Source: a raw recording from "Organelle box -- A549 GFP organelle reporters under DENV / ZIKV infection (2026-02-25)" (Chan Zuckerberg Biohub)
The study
Live A549 human lung adenocarcinoma cells, each well carrying one GFP-tagged organelle marker (EDC4, MAP1LC3B, NCLN, ATP1B3 or GOLGA2), were imaged in 3D on a spinning-disk confocal in two uninfected wells, a Dengue-virus well and a Zika-virus well per marker.

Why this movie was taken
It is one of 8 Zika fields (well D3) with the NCLN marker, part of a collection made to follow organelles over time with and without infection; it was not chosen for what it shows. Left: GFP-NCLN, an endoplasmic reticulum marker, as a maximum projection that may not span the whole cell depth, reduced in size, gamma 0.7, brightest parts can saturate. Right: label-free phase, one plane, of the same field. Scale 0.352 µm per pixel. Four frames, at 0, 6, 12 and 18 h after the first; virus was added a few hours before filming, dose not given. No channel reports which cells are infected. Cells can move, divide or detach unseen between frames. Contrast is fixed; bleaching, drift and focus are uncorrected. Uninfected and Dengue fields were filmed the same way for comparison.

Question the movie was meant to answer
Do the distribution and brightness of the ER marker, and the shape and number of the cells, change over 18 h in a Zika-exposed well, and if so, in which cells and when?

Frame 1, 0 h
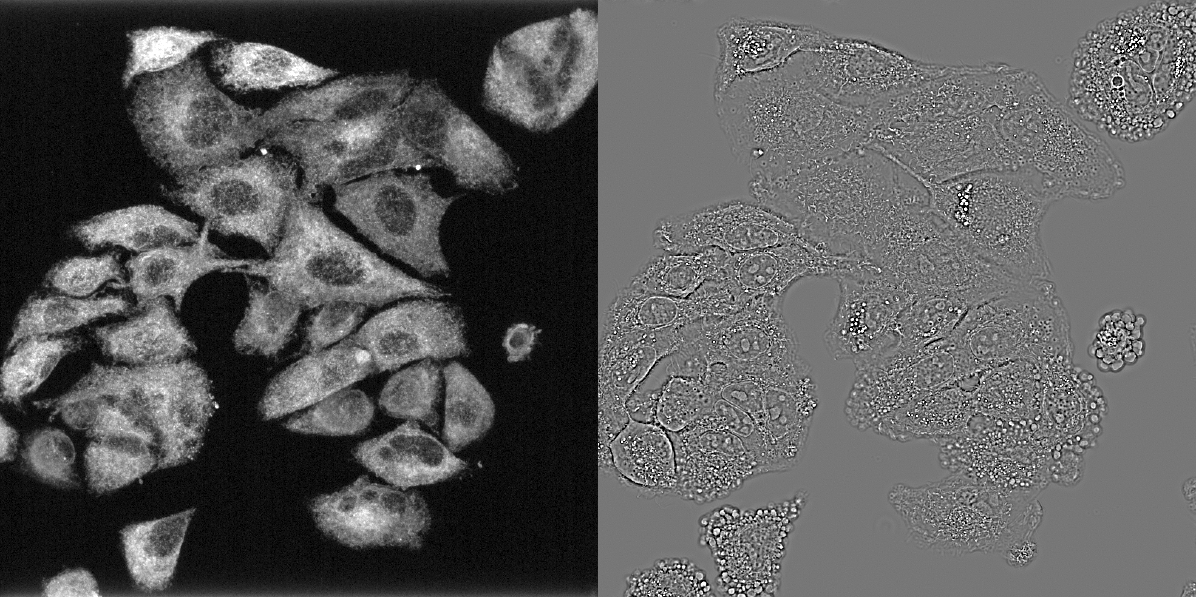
These A549 epithelial cells carry GFP on NCLN (nicalin), an ER membrane protein that sits in a complex with the Sec61 translocon and helps insert proteins that cross the membrane several times (PMC7505659). The ER runs from the nuclear envelope to the cell edge, making and folding membrane and secreted proteins. Zika depends on it: in other studies the viral polyprotein is inserted there, and viral proteins gather ER membrane into replication compartments beside the nucleus (PMC10754076). The experiment asks whether exposed cells reorganise their ER this way, or die, over 18 h.

At this point, a few hours after virus was added, most cells are adherent and spread in loose islands. NCLN fills their cytoplasm as a fine, grainy network, leaving nuclei dark and outlining a few envelopes. Two flat, dim cells of the upper island already have a diffuse NCLN-rich zone beside the nucleus, but no compact bodies. NCLN brightness differs between neighbours, probably through expression or cell thickness, so it cannot identify infection.

Some cells already look stressed. Phase shows rounded protrusions, probably blebs, along the margins of several cells, including a large rounded cluster at the upper right that holds several nuclei and at least one internal cell border. A small isolated cell is shrunken and covered in them, probably dying. Uninfected wells contain blebbed cells at the same time, so handling or ordinary turnover can explain this without Zika.

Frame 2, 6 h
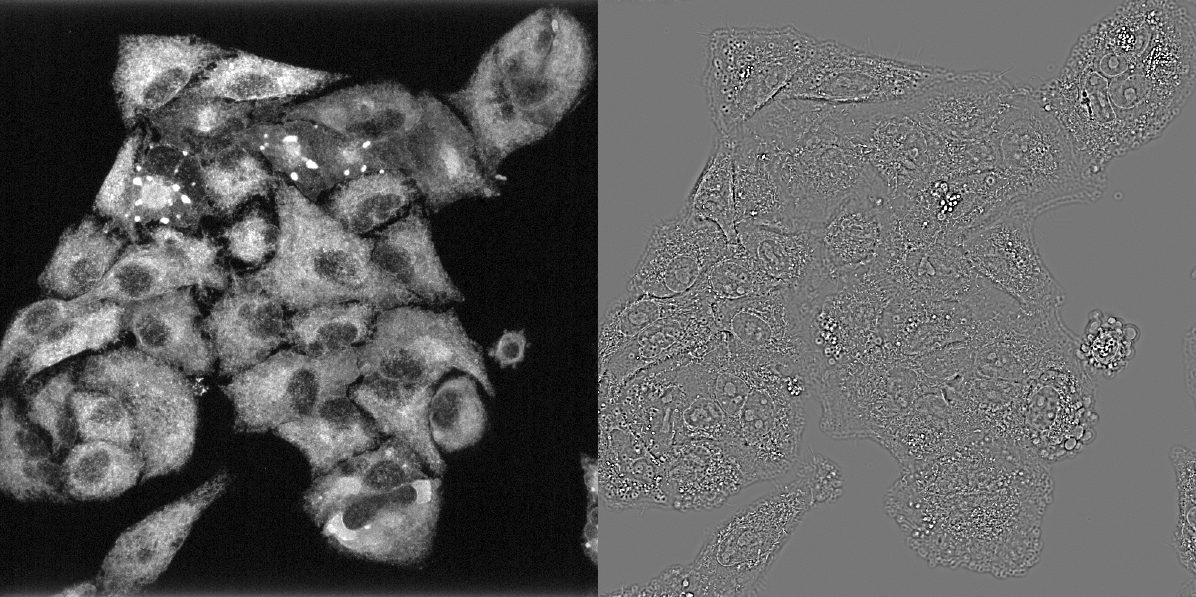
A few cells have reorganised their ER sharply, while most keep the fine network. In the upper island, about three flat cells now gather NCLN into bright, compact bodies, most 1 to 4 µm across, around a dense mass of up to about 10 µm, and the outer cytoplasm of the left one has become very dim. Two more cells there have a dense mass beside the nucleus but no scattered bodies, perhaps an earlier or milder state. This suggests that existing ER membrane, or the NCLN in it, was redistributed rather than simply made in greater amount.

Such many-bodied, emptied cells are absent from three uninfected fields. In Zika-infected HeLa cells, ER likewise clusters at many sites before converging beside the nucleus, though that became prominent from about 16 h after infection (PMC10754076), so this onset may be early. Zika is plausible, but stacking of ER by an overexpressed membrane protein (PMC8430881) or ER stress could look similar.

The lowest cell has dense NCLN plates at both ends of a long dark region, probably its nucleus. One blebbed uninfected cell shows a similar bright crescent, so plates alone are weak evidence.

The cells with compact bodies remain spread in phase, so the change is not just rounding before death. The upper-right cluster has spread, lost most of its blebs and reached the island, so its earlier blebbing was reversible. The shrunken isolated cell has not recovered.

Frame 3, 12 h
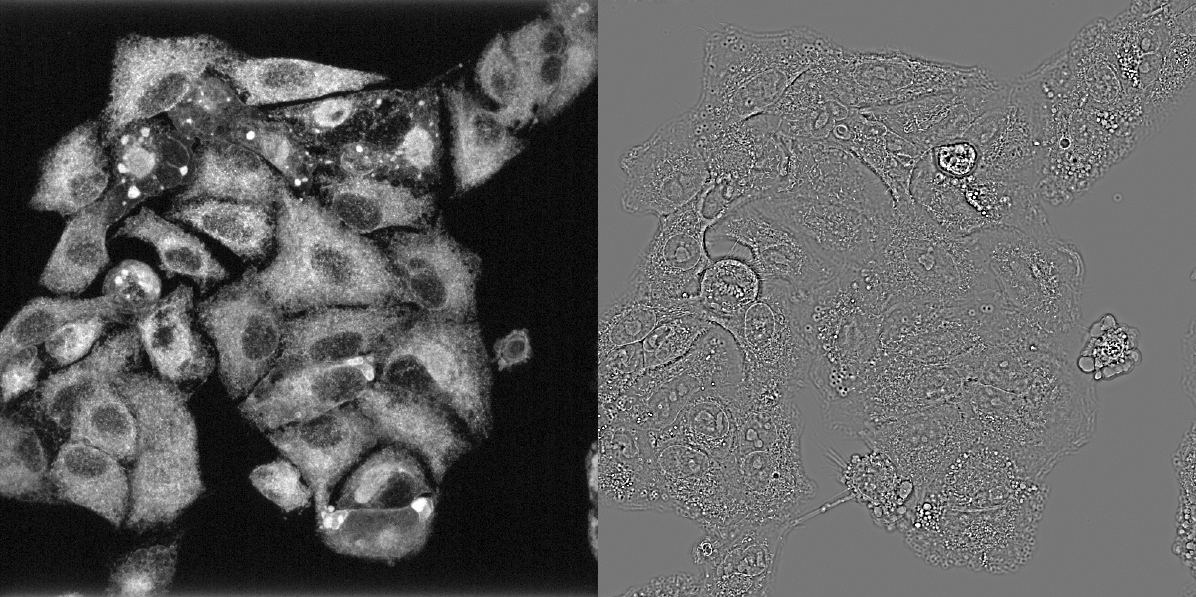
The ER rearrangement matures in the cells that had it and takes in more of their neighbours. In the left affected cell, NCLN now sits in roughly nine bodies instead of about fifteen, the largest nearly 5 µm, around the same central mass, as if smaller ones had merged. To the right, at least two cells that kept a network at 6 h have lost most of it and concentrated NCLN into masses about 11 µm across, one ring-shaped, with scattered small bodies. Most other cells keep the fine network. Another field of the same Zika well now has a cell of this kind, while three uninfected fields and one Dengue field do not. Clustering, growth and merging of ER is how Zika builds its perinuclear compartments in HeLa cells (PMC10754076), so Zika is favoured, although aggregation of tagged protein is not excluded.

The upper of the two lowest cells has gained a large dense mass beside a dark, smooth compartment, probably its nucleus. The very bright NCLN at the left end of their shared border overlies refractile, bleb-like vesicles, so part of it may not be rearranged ER. One mid-island cell has gained a dense patch without visible blebs.

Among the affected cells on the right, phase shows a refractile round body about 14 µm wide that encloses faint NCLN and one bright body. It may be one of them rounding up, or a dying neighbour. A smooth, round cell on the left, with retraction fibres and a coarse central band, is probably in mitosis, though its NCLN clumps are unusual. Below the island, a shrunken, blebbing cell trails thin fibres; it is stressed, perhaps dying, and has no large NCLN bodies.

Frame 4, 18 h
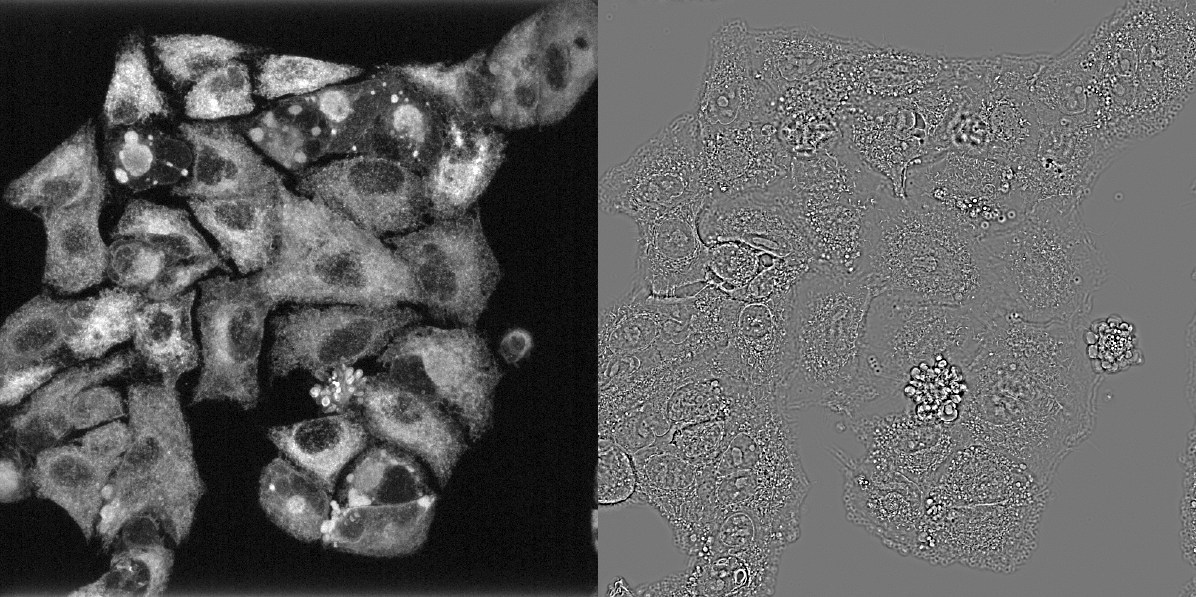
The ER-clustered cells have gone further, and cells elsewhere now show the change. In the upper island, NCLN sits in large, smooth, rounded masses, several beside nuclei, in cytoplasm that has lost most of its network signal. The left cell is down to about five bodies, one fused into a lobe on the central mass. The two largest masses on the right stay near 11 µm, so their growth has slowed or stopped while small bodies still coarsen. Coalescing ER membrane probably produces this. Zika fits, and masses this large lie in the size range of its perinuclear compartments in HeLa cells (PMC10754076), though tagged-protein aggregation is still possible.

The blebbing cell below the island has respread, and it now holds a compact NCLN mass about 7 µm wide and a smaller bright body. The lowest cells also hold compact bodies around a dark nuclear region. Rounded bodies of about 4 µm have appeared at margins of cells in the lower-left island and the upper-right cluster, though phase cannot tell whether these are ER bodies or protrusions. Most cells still keep a fine network.

One mid-island cell has probably died: a tight cluster of NCLN-containing blebs occupies its place, with a gap beside it. It had a dense NCLN patch at 12 h while still flat, so ER change may precede death in some cells. Phase also shows two coarse, refractile lumps over the upper island without matching NCLN, perhaps remnants of dead cells.

Two small apposed cell bodies occupy the place of the round left cell, one with a lobed nucleus and a dense NCLN mass. They could be daughters, but the division itself fell between frames.

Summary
NCLN marks the ER of these A549 cells, the membrane network where they make membrane and secreted proteins, and which other work shows Zika remodels for replication. At 0 h the ER is a fine network through the cytoplasm of nearly every cell, although several cells are blebbing. By 6 h about three flat cells in the upper island have gathered NCLN into bodies of 1 to 4 µm around a dense central mass, and the lowest cell has dense plates beside a dark region. At 12 h the bodies in the left affected cell are fewer and larger, and at least two neighbours on the right have lost their network to masses about 11 µm wide. By 18 h the upper-island cells hold large rounded masses in dim cytoplasm, which suggests that membrane or tagged protein coalesced from the network, and a cell below the island has gained a similar mass. Most affected cells stay spread, but a refractile rounded body among them at 12 h may be one rounding up. Most other cells keep a normal network, and the island remains well populated. Blebbed cells at the upper right and below the island respread, while one mid-island cell, which had a dense NCLN patch at 12 h, probably dies between 12 and 18 h.

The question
The movie answers this partly. ER distribution changes clearly in a minority of cells: compact bodies are absent at 0 h, present at 6 h in the upper island, and found in more cells and more consolidated at 12 and 18 h. In these cells NCLN brightens locally and dims in the surrounding cytoplasm. Across the field, the median NCLN signal falls about 10% over 18 h, within the range of three uninfected fields (about 1 to 14%), so it gives no sign of a Zika effect on overall brightness. Blebbing and respreading are mostly reversible and occur in uninfected wells too. The area covered by cells grows, and there is no widespread cell loss, but six-hour gaps prevent reliable counting of deaths and divisions.

Cells emptied of network and holding many NCLN bodies also appear in another field of this Zika well by 12 h, but not in three uninfected fields or one Dengue field. This favours Zika as the cause. It does not prove it: there is one Zika well, affected cells are few, and no channel reports infection.

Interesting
1. The NCLN bodies coarsen into fewer, rounder masses, as Zika-driven ER clusters do in HeLa cells when they grow, merge and converge beside the nucleus (PMC10754076). They could be such compartments, stacked ER formed by the tagged protein, or protein aggregates. I am confident of the coarsening, less so of merging, and unsure of the material. Imaging every few minutes, photobleaching recovery, staining for viral NS3 and double-stranded RNA, and correlative electron microscopy would separate these.

2. Affected cells sit beside one another, in the upper island and at its lower tip, and neighbours join between 6 and 12 h. This could reflect local virus spread, staggered progress of infections that began together, or sister cells sharing high expression or an inherited susceptibility. The grouping is visible but rests on few cells. Lineage tracking with an infection reporter, compared with uninfected wells, would test it.

3. Heavily blebbed cells can respread, whereas the small isolated cell stays shrunken and blebbed for 18 h yet keeps NCLN signal. Blebbing may be recoverable contractile stress in some cells and a stalled or dead state in others. I am fairly sure that the upper-right cluster recovered, less of the others. Caspase and membrane-integrity dyes, with ROCK inhibition, would distinguish them.

